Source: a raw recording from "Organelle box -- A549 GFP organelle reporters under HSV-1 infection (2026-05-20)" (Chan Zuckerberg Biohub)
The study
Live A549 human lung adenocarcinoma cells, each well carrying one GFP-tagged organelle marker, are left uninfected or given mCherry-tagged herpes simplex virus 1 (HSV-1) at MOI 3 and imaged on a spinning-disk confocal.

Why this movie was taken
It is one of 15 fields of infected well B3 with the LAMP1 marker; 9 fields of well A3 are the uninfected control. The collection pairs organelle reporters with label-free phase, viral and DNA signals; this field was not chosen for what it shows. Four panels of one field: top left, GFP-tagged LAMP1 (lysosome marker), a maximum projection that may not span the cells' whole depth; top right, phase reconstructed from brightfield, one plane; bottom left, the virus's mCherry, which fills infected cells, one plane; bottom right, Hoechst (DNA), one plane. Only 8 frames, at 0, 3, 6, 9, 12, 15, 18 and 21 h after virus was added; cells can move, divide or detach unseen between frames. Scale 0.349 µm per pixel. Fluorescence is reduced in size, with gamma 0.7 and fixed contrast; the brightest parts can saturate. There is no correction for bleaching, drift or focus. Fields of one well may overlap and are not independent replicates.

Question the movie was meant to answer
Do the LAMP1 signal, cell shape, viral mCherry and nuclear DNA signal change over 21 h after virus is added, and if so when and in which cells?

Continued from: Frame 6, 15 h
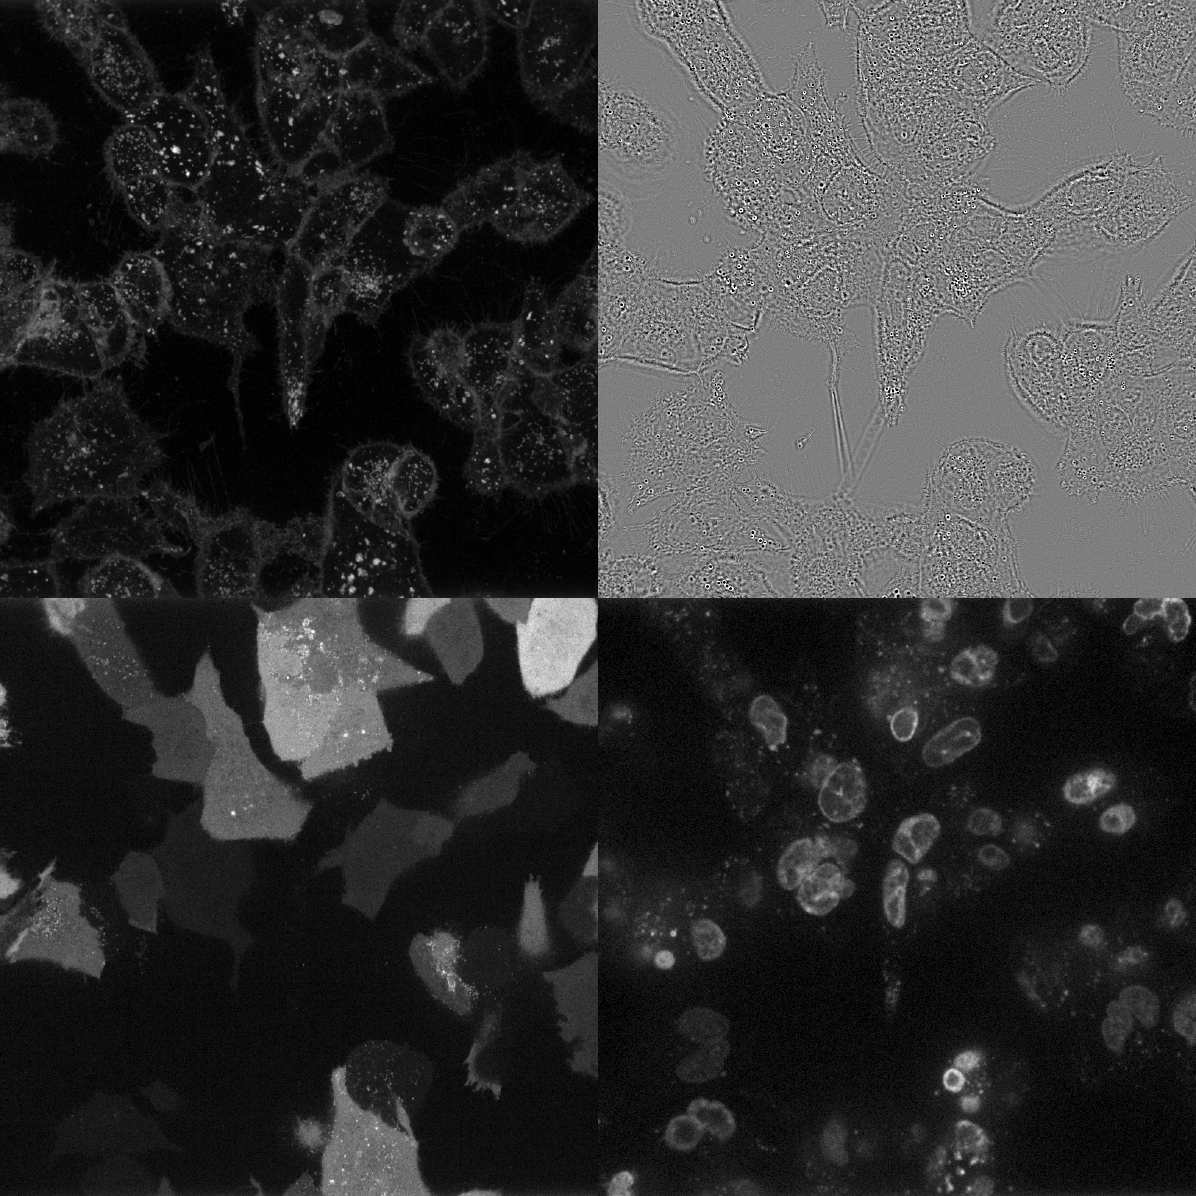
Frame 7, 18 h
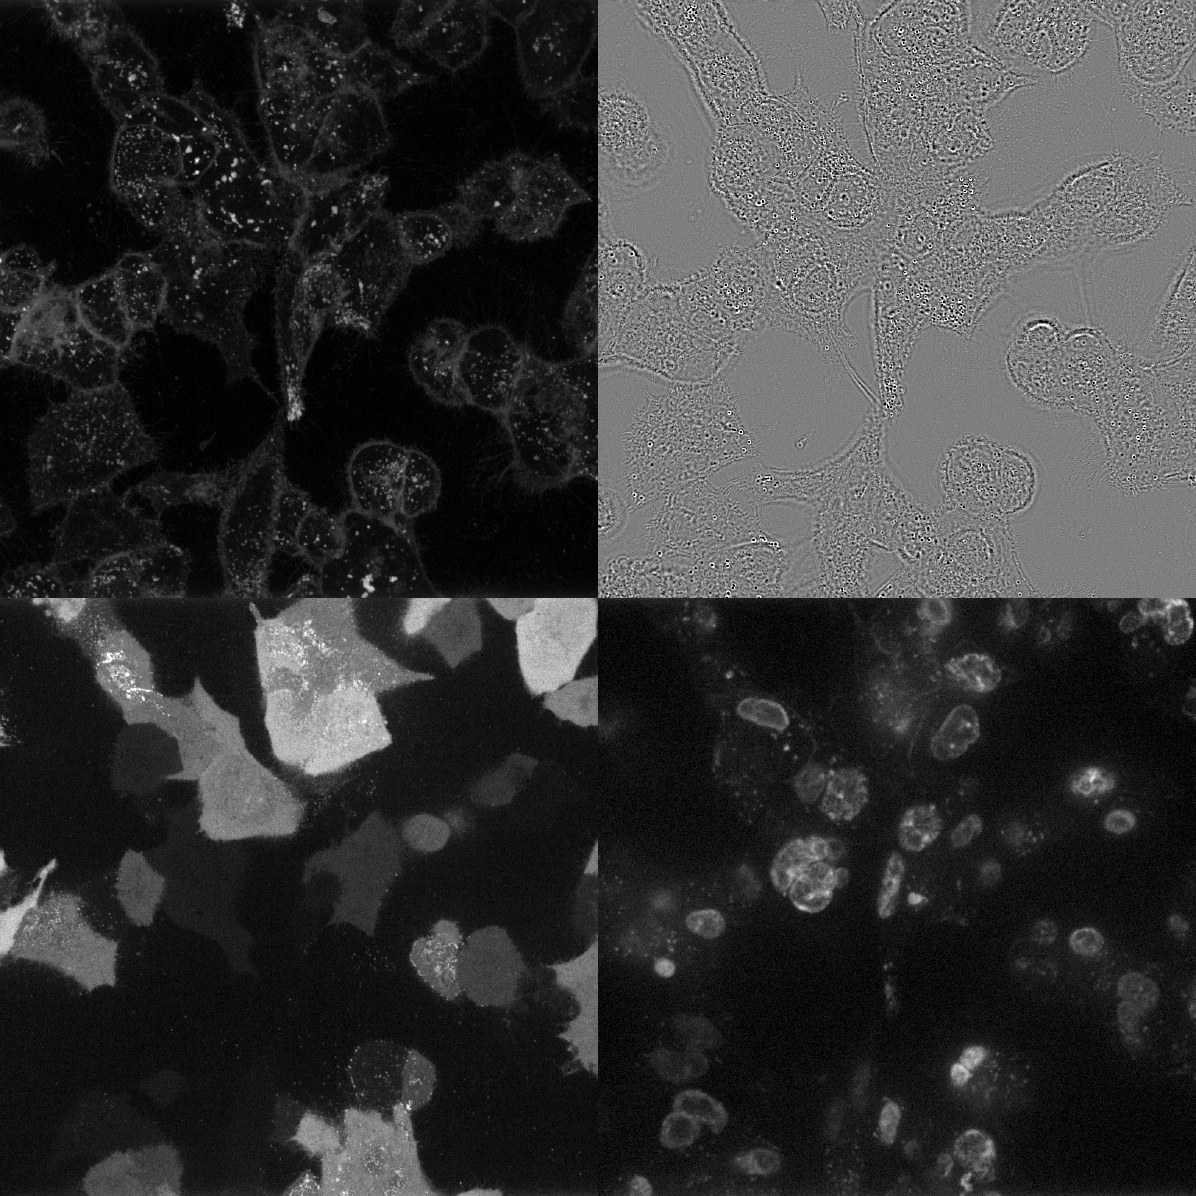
Infection is still advancing in lagging cells, while the corner cell stays on its plateau and the upper island nears one. Since 15 h, viral mCherry has risen in lower island members and roughly tripled in the rounded cell beside the grainy one, but the spread central cells remain faint, so progress is still uneven. One spread cell in the lower part of the field stays close to background.

The elongated cell joining the upper cluster has both brightened and acquired coarse mCherry grains and a curved strand. These lie between its LAMP1 bodies rather than on them, which weakens a purely lysosomal explanation; aggregates, other membrane compartments or a folded cell edge are alternatives. Large LAMP1 bodies persist in several cells, but small puncta keep thinning out, so lysosomes are being lost from view without vanishing.

Tiny mCherry specks now dot the bare substrate between cells, where almost none lay at 15 h. They could be released virus, vesicles or debris; some may also be left along retracting edges.

Several nuclei now show a finer mesh of Hoechst strands around many dark spaces, probably as viral compartments remodel chromatin further, though a shifted focal plane could contribute. The blebbed cell's DNA is now compact, bright lumps, and a small rounded cell in the central island holds a similarly condensed nucleus, as in dying cells.

Cells still pull and move: a lower cell with barely detectable mCherry now tapers up to the tethered tip, so tension or active spreading persists there.

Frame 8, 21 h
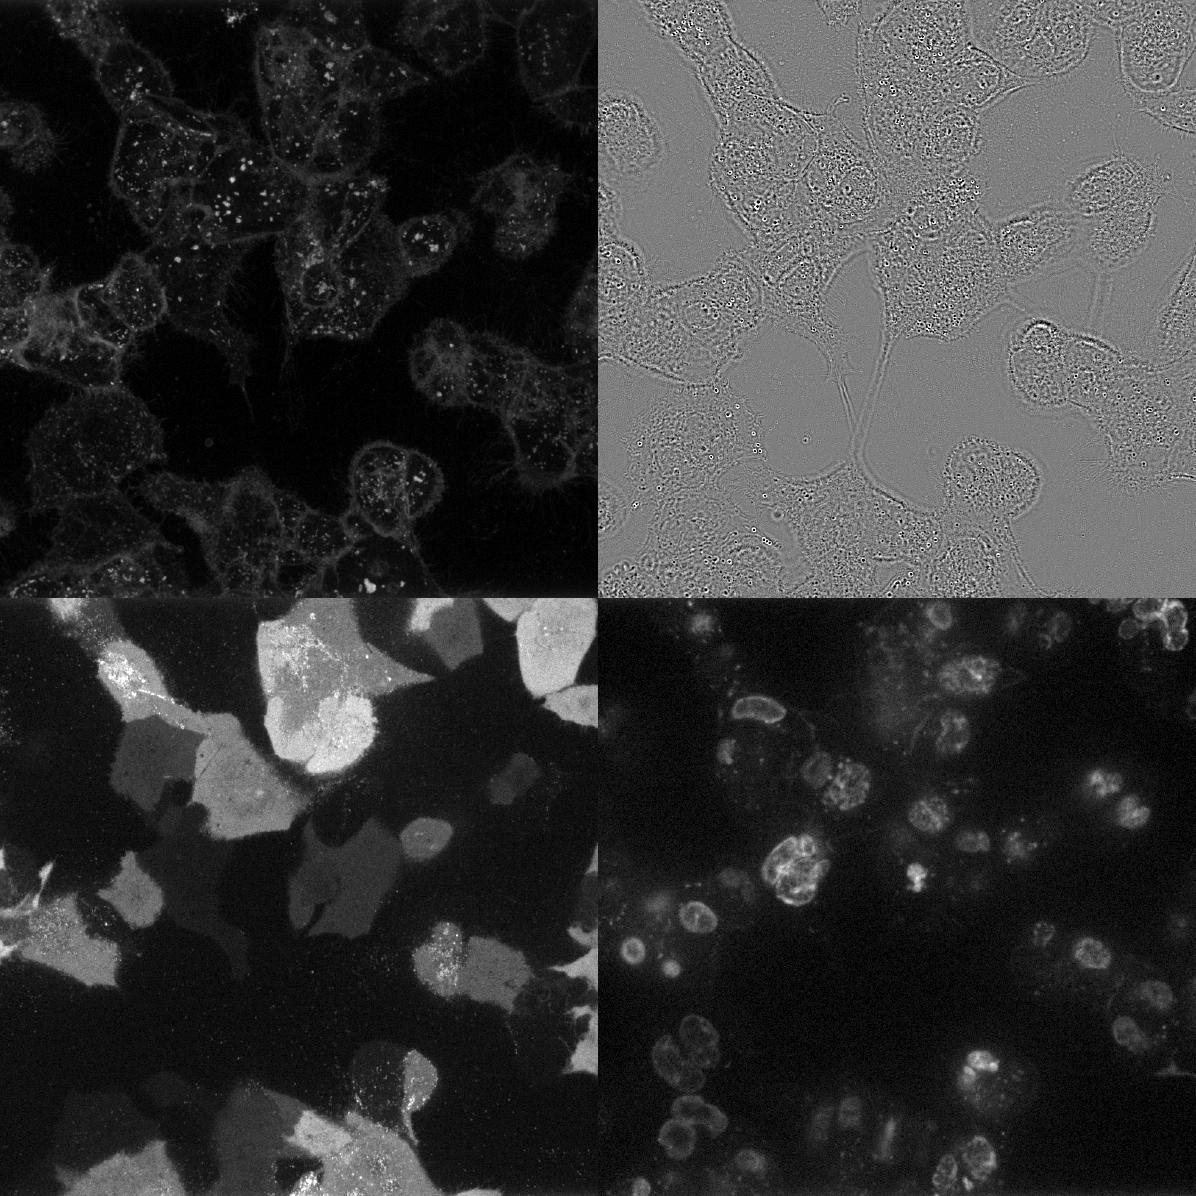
Late infection is still recruiting lagging cells while the brightest ones change little. The lower cell that was barely positive at 18 h is now clearly, though still modestly, positive. It started so late that either a long delay or spread from neighbours could explain it. The rounded cell beside the grainy one has brightened and become angular again. The spread mCherry-dark cell in the lower part of the field stays flat and attached, so not every cell has followed.

Adhesion and tension change locally. The elongated central cell has apparently withdrawn its LAMP1-rich tip into the island, leaving a thin tether, and its former elongated nucleus is no longer in plane. The lower cell has lost its taper and flattened, as expected if tension between them was released. Strong mCherry at two edges has broken into ragged patches in this plane, but LAMP1-bearing cells still cover those places, so retraction or lifting is as likely as death.

Several nuclei show coarser cords or a speckled mesh of Hoechst, consistent with continued chromatin remodelling. mCherry specks on the bare substrate have multiplied further, consistent with continuing release or shedding.

Swollen LAMP1 bodies persist, but detectable puncta are down to about a third of the number at 0 h, while uninfected fields keep or gain theirs. Some of this must be cells piling up or leaving, yet density within the remaining cell area is also nearly halved, so lysosomal LAMP1 is truly depleted, dimmed or merged in the infected sheet.

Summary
HSV-1 takes over the nucleus to copy its genome, while the cell around it is remodelled. At 0 h the A549 cells formed a nearly confluent sheet with dispersed LAMP1-positive lysosomes and mostly textured nuclei, some already abnormal. Viral mCherry was not visible at 3 h, clear in one corner cell and faint in a second, separate cell at 6 h, and present in about ten cells at 9 h and more than twenty cells or cell parts by 12 h. The corner cell levelled off from 12 h, while lagging cells kept brightening to 21 h and one spread cell stayed dark. Gaps opened by 6 h and grew to about 40% of the field, with cells in islands joined by tethers. Nuclei first became smoother by 9 h, then many had bright Hoechst rims and dark interiors by 12 h and coarser strands or meshes by 18 to 21 h, probably as replication compartments displaced chromatin. Detectable LAMP1 puncta fell steadily to about a third, and from 15 h some cells clearly held swollen bodies. From 18 h mCherry specks appeared on the bare substrate. A few cells had condensed or fragmented DNA, but widespread death was not shown.

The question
Yes: all four readouts change, and uninfected fields show which changes go with virus. Viral mCherry appears at 6 h in the corner cell and spreads unevenly through 21 h; controls have none. Cell shape changes from 6 h, including in mCherry-negative cells, whereas uninfected cells close their gaps and their nuclei increase in number. Nuclear DNA smooths by 9 h and is clearly partitioned by 12 h, including in faint cells; control nuclei keep their texture. LAMP1 puncta become fewer throughout and swell in some cells, most clearly at 15 h in a strongly positive cell; in controls their number holds or rises and enlarged bodies become rarer. Hoechst dimming is less informative, because controls fade too. Limits remain: controls come from one other well that started sparser, three-hour gaps blur onset and identity, and rounding and focus affect Hoechst and LAMP1.

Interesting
1. Chromatin remodelling and mCherry level are poorly matched. Nuclei smooth before most cells are mCherry-positive, and a weakly positive cell in the central island has a strikingly partitioned nucleus at 15 and 21 h. Reporter output may lag or be limited independently of replication. Confidence is moderate, because cells overlap and lift from focus. Staining for ICP8 with mCherry measured in the same cells would test it, with a viral polymerase inhibitor as control.

2. Retraction precedes detectable mCherry in many cells. It recurs in two other infected fields and in none of three uninfected ones, so imaging alone does not cause it. Early viral proteins could weaken adhesion, or the inoculum or starting density could matter. Rounding is known at the early-to-late switch of HSV-1 infection in fibroblasts [PMC7948757], which the reporter may lag. UV-inactivated virus at matched density, imaged more often with an adhesion marker, would separate these.

3. LAMP1 puncta are lost while survivors enlarge, and mCherry grains at 18 h lie between LAMP1 bodies rather than on them. Lysosomes may fuse, lose LAMP1 or merge by crowding, and the grains may be aggregates, autophagic material or other membranes. Confidence is good for fewer puncta but low for the cause, since LAMP1 is projected and mCherry is one plane. Matched z-stacks with LC3, capsid and acidity markers would help.

